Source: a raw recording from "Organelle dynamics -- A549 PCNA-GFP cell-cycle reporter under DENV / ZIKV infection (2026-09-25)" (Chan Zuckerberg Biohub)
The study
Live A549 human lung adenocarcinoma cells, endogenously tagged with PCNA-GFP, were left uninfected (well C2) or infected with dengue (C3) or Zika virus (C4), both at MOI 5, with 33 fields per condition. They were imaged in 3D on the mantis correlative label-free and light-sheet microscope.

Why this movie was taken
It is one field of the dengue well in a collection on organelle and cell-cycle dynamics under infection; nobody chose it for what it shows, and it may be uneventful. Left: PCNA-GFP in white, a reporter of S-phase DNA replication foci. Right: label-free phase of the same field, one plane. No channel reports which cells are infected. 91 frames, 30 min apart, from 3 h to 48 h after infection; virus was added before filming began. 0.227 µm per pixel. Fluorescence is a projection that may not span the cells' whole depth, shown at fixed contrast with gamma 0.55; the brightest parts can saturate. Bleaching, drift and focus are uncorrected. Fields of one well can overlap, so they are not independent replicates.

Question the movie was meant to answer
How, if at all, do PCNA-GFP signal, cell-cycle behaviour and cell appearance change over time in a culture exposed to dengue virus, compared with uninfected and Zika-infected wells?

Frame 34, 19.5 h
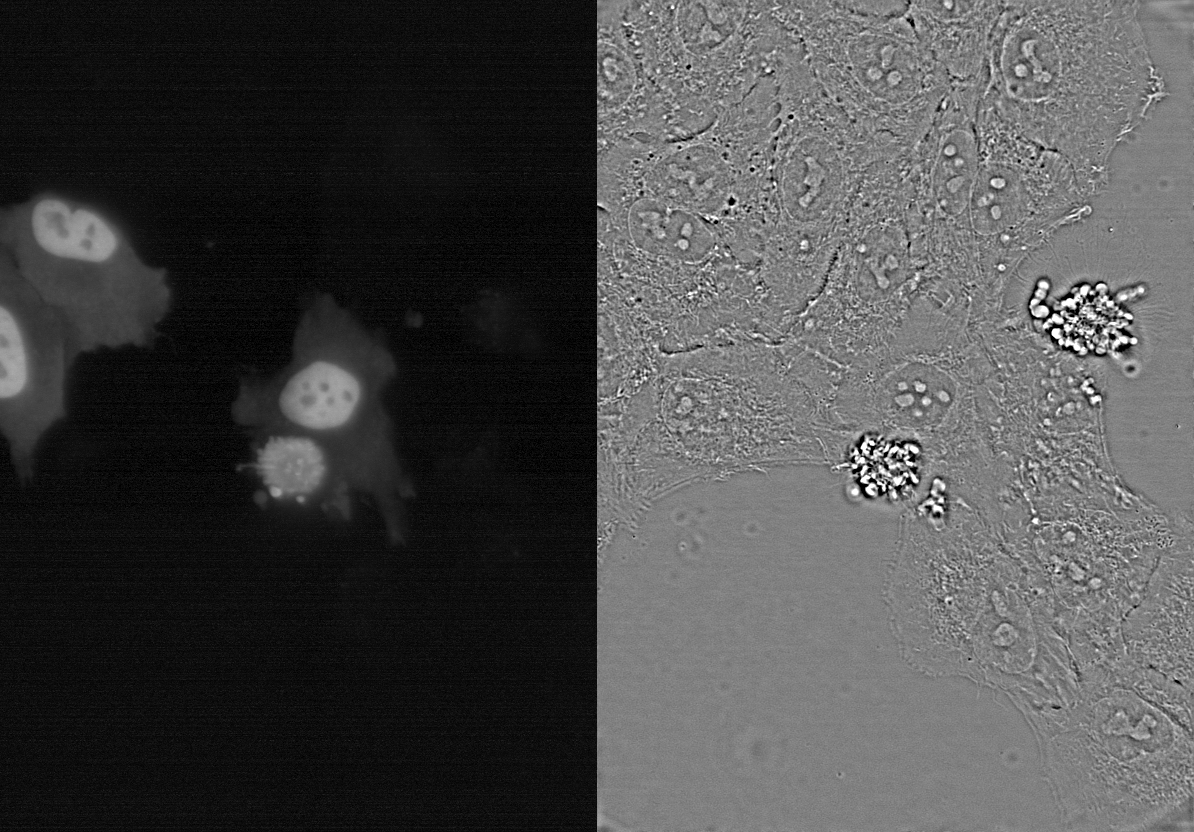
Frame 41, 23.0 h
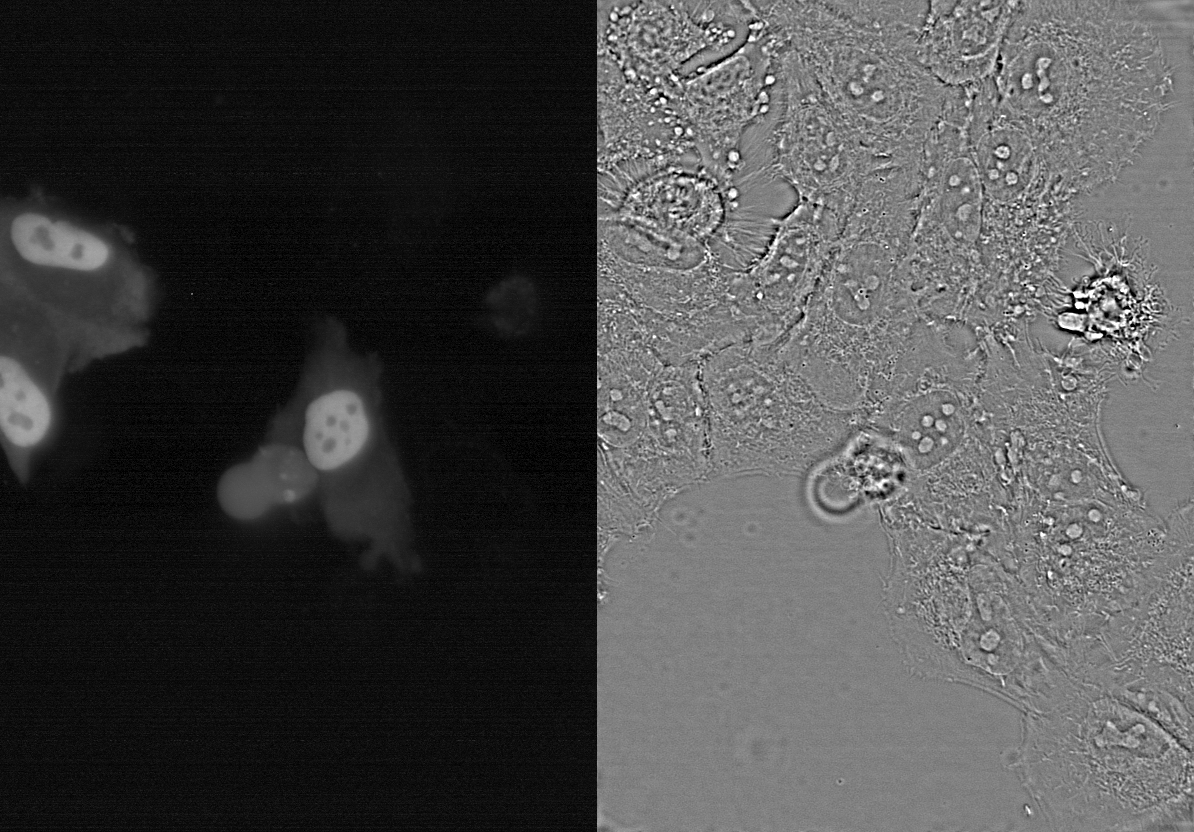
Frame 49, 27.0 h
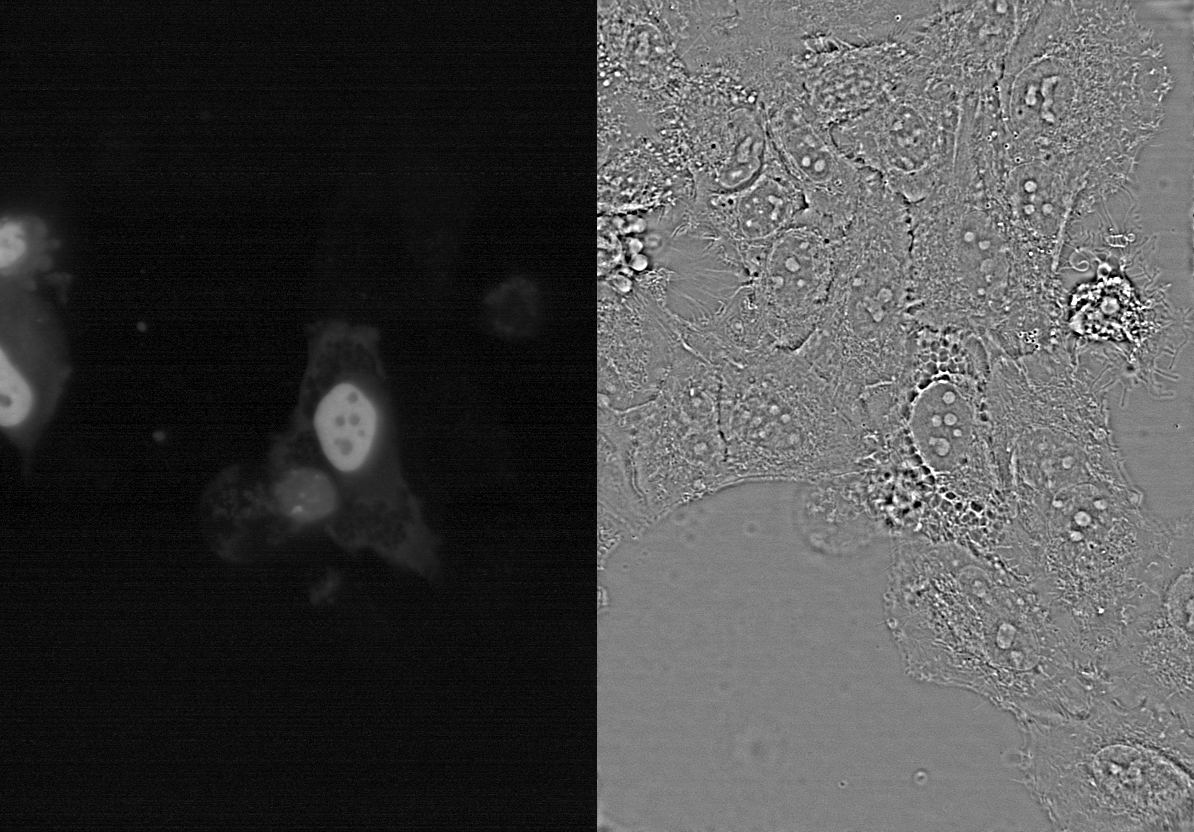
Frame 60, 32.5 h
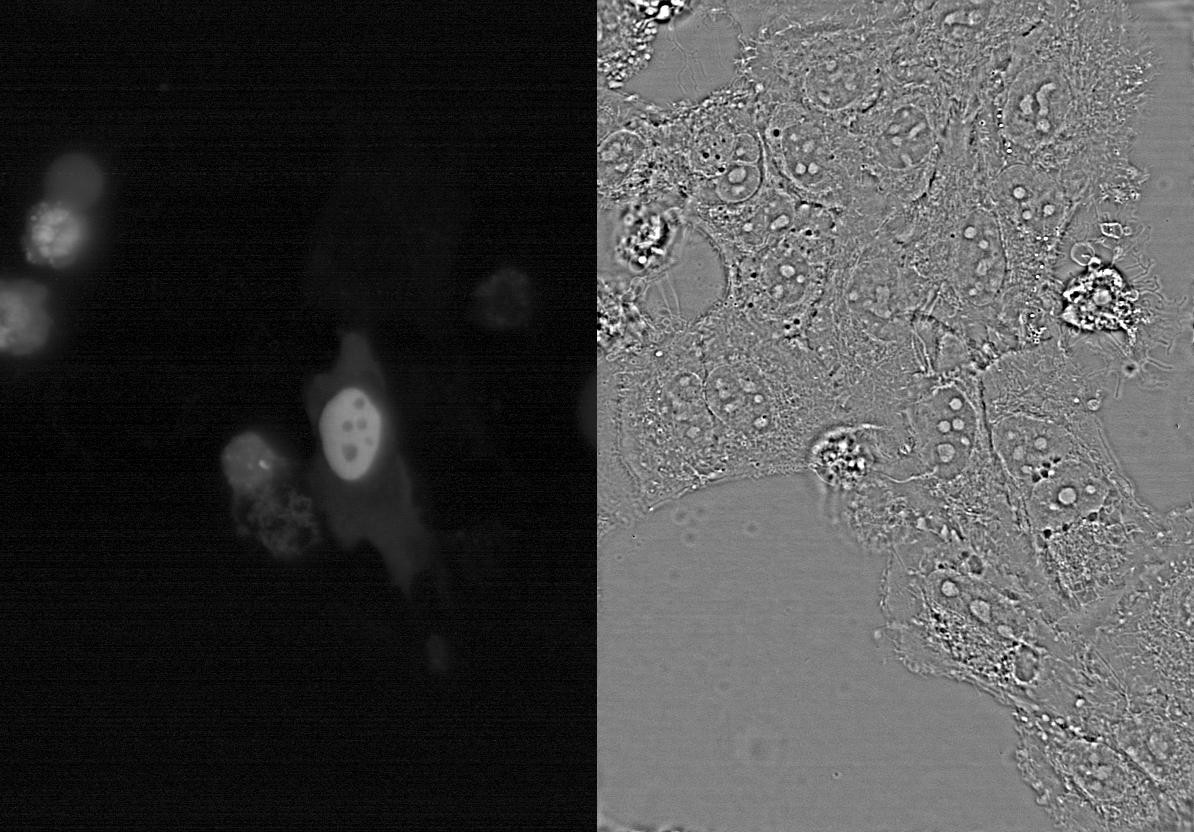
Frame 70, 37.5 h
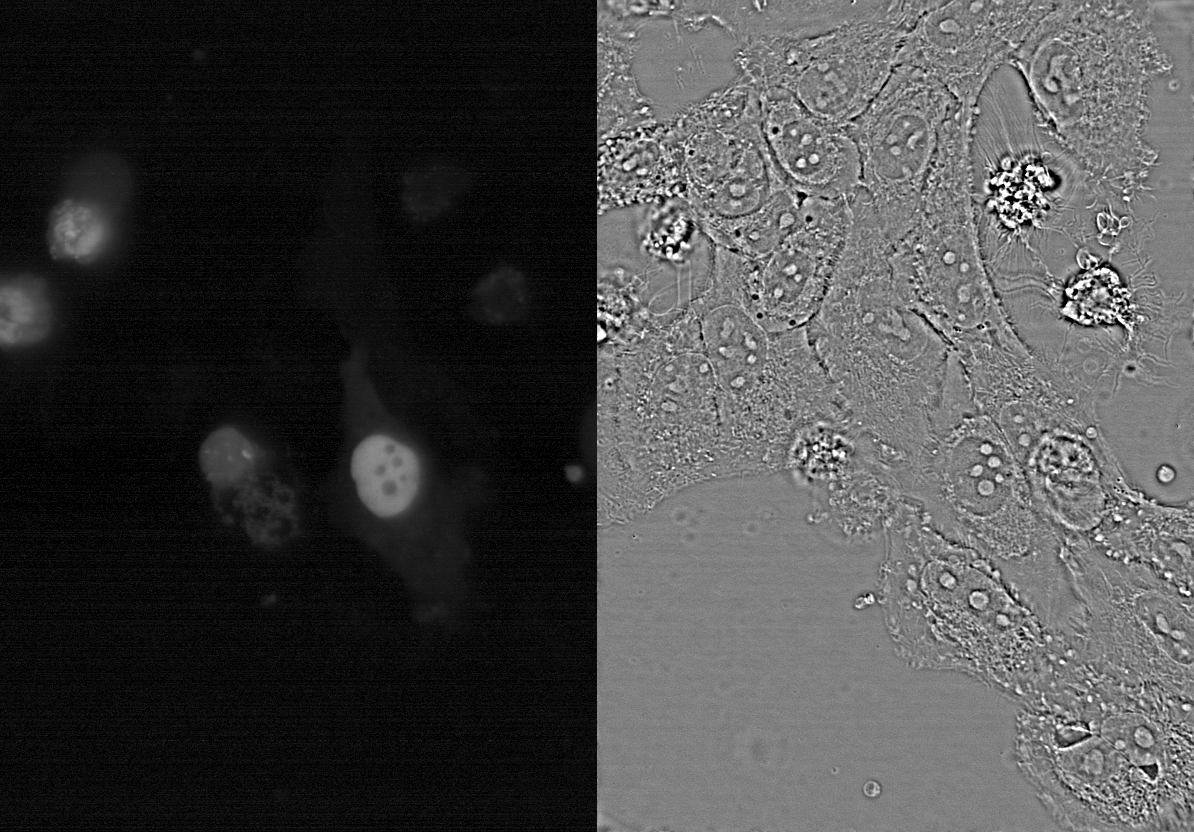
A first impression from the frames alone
Reversible vacuolation appears in neighbouring cells one after another, starting as the adjacent corpse ruptures. Seen: PCNA-excluding vacuoles crowd the surviving sister's nucleus from about 26-26.5 h and clear by 31 h. The lower-edge cell foams around 30-31 h and clears by about 33.5 h. The dark cell on the other side carries vacuoles at 32.5-33.5 h and loses them by 35 h. The corpse's balloon fades and becomes ragged at 25-27 h, touching the first cell, and its remnant then lies beside the second. Each episode lasts hours and reverses. Inference: vacuolation could be a response to corpse contents (macropinocytosis, debris uptake, osmotic or ATP signalling) passed locally between neighbours, rather than a fixed stage of each cell's infection. Another dark cell vacuolated at 29 h beside the left dying pair, also near corpses. Staggered infection or chance could give the same order, with only about four cells.

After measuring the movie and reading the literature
Brief foaming of cells in dengue-exposed cultures
In one dengue-exposed well, nine cells in three films filled with bubbles about a day after infection and eight cleared within hours; four had a dead or dying cell beside them, and others did not, so the cause is not settled.

The tests that would decide the cause were not possible here: no corpse-distance null was run, no channel marks infection, and the vacuoles have no marker. The observation itself holds. The surviving tagged sister fills with polygonal, PCNA-excluding vacuoles from 26-26.5 h and is clear by 31 h; the lower-edge cell follows at 30-33 h and, weakly, the cell on the other side at 32.5-34 h. Blob counts go from 2-8 to about 40 and back to 8, from 1 to 28 to 6, and from 3-7 to 21 to about 10. A further cell foams at about 29 h beside the left dying pair, though its window count does not show clearing.

Could the data form create this? The fluorescence is a projection with gamma and may miss depth; phase is one plane. In the sister both agree, so focus loss cannot explain it. The other main-movie cells rest on phase alone, but their nucleoli stay sharp as the foam goes. The balloon's GFP values are single spots. The 30 min interval limits timing.

The corpse idea is not established. The balloon dims from 23 to 26 h while swelling, and the sister's onset falls within about an hour of the last drop. Yet the corpse had touched it since 19.5 h, vacuoles showed no up-down bias, and the next two cells followed about 4 and 6.5 h later.

Across three dengue fields I found nine foaming cells; eight cleared and one died. Four had a dead or dying cell or remnant in contact at onset, four had none touching in view, and one touched a rounded cell that did not rupture. Four of nine may exceed chance; this is untested. Two of the cells without contact sit at the field edge, and one of these has a neighbour that collapses an hour after onset. Only 0158 cell 1 is a clean exception (0 to 29 to 2 blobs, 23.5-28 h approximately 24.5-28 h). Rupture is thus probably not required, but a contribution stays open.

Two mock fields showed vesicles that mostly accumulate (2 to 86; 17 to about 80), with partial falls (37 to 17; 86 to 56), and no brief foam in the frames viewed. An automatic detector listed as many short clusters in mock as in dengue, so the contrast is by eye, not blind. Zika was too sparsely viewed.

I favour a staggered, cell-intrinsic swelling, about 50%; infection of these cells is inferred. The record reports nothing. The nearest opened paper, on BK polyomavirus, already describes transient vacuoles and vacuolation around lysed cells. What remains new is a recovery within hours in dengue-exposed A549 cells.

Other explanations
1. Corpse contents, debris or released virus trigger neighbours, about 30% as a main cause. For: 4 of 9 in contact; A's coincidence; 0158 cell 3 (4 to 27 blobs, f50-51; this window also contains the corpse, so part of the rise may be corpse texture; foam itself is visible); BK virus precedent. Against: 0158 cell 1; no up-down polarity in A; hours of delay for B and C; A's hours of contact without foam. GFP-negative vacuoles do not exclude it.
2. Early step of dying, about 12%. For: 0158 cell 2 (1 of 9) foams then collapses at f53; C dies about 3 h after clearing. Against: 8 of 9 clear; A lives about 15 h longer and B survives to 48 h.
3. Ordinary A549 vesicles, about 8%. For: mock cells make many vesicles and their counts also fall at times: 37 to 17 over f30-46 in 0050, and 86 to 56 over f76-90 in 0355. Against: overall they build up as separate spheres (2 to 86 over 18 h in 0355; 17 to about 80 in 0050) and no 2-4 h foam was seen.
4. Imaging artefact: excluded for A, where phase and GFP exclusion agree, and unlikely for the others, whose nuclei and nucleoli stay sharp as the foam goes.

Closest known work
Nearest opened: PMC11581322 (passages), BK polyomavirus in renal epithelial cells. Same: transient vacuoles that vanish without apparent harm in a fraction of cells, and a late wave starting in cells directly surrounding lysed cells, which is close to the first reader's idea. Differs: DNA virus, renal cells, endo-/lysosomal vacuoles from massive virus uptake, lasting many hours.
PMC9640912 (opened at passages): live ER imaging in dengue-infected U2OS cells; ER signal rises with infection. The returned passages describe no foam and no reversal; the full paper was not read.
Not opened, abstract openings only: PMC7508361 and PMC9555206 (Zika cell death in myoblasts; Zika vacuoles as a paraptosis signature in neural progenitors); PMC8121593 (dengue exposure vacuolises blood monocytes); PMC7048872 (macropinocytosis of necrotic debris); PMC5342458 (review of vacuolisation).
Left as new: an hours-long, reversible foam in individual A549 cells of a dengue-exposed culture. Transient virus-associated vacuolation, and vacuolation around lysed cells, are already known.

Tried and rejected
An automatic space-time cluster detector did not separate dengue from mock: it listed 2, 4 and 4 clusters in the dengue fields and 5 and 7 in the mock fields, all lasting 1.5-4 h. That went against the dengue contrast. It was set aside because it breaks up mock vesicle fields that persist by eye, and it missed known cells B and C; but the mock contrast therefore rests on images and fixed windows. Whole-field blob counts rise in every well and do not separate conditions. A corpse-distance permutation test was not run: nine hand-found cells, and corpses outside the field or plane are unseen. Foaming cells were found by eye, not blind to condition. Polarity was tested only above/below the nucleus in A. Zika and whole-field mock views were too sparsely sampled to rule out 2 h episodes; closer mock views were every 1-3 h on parts of the fields.

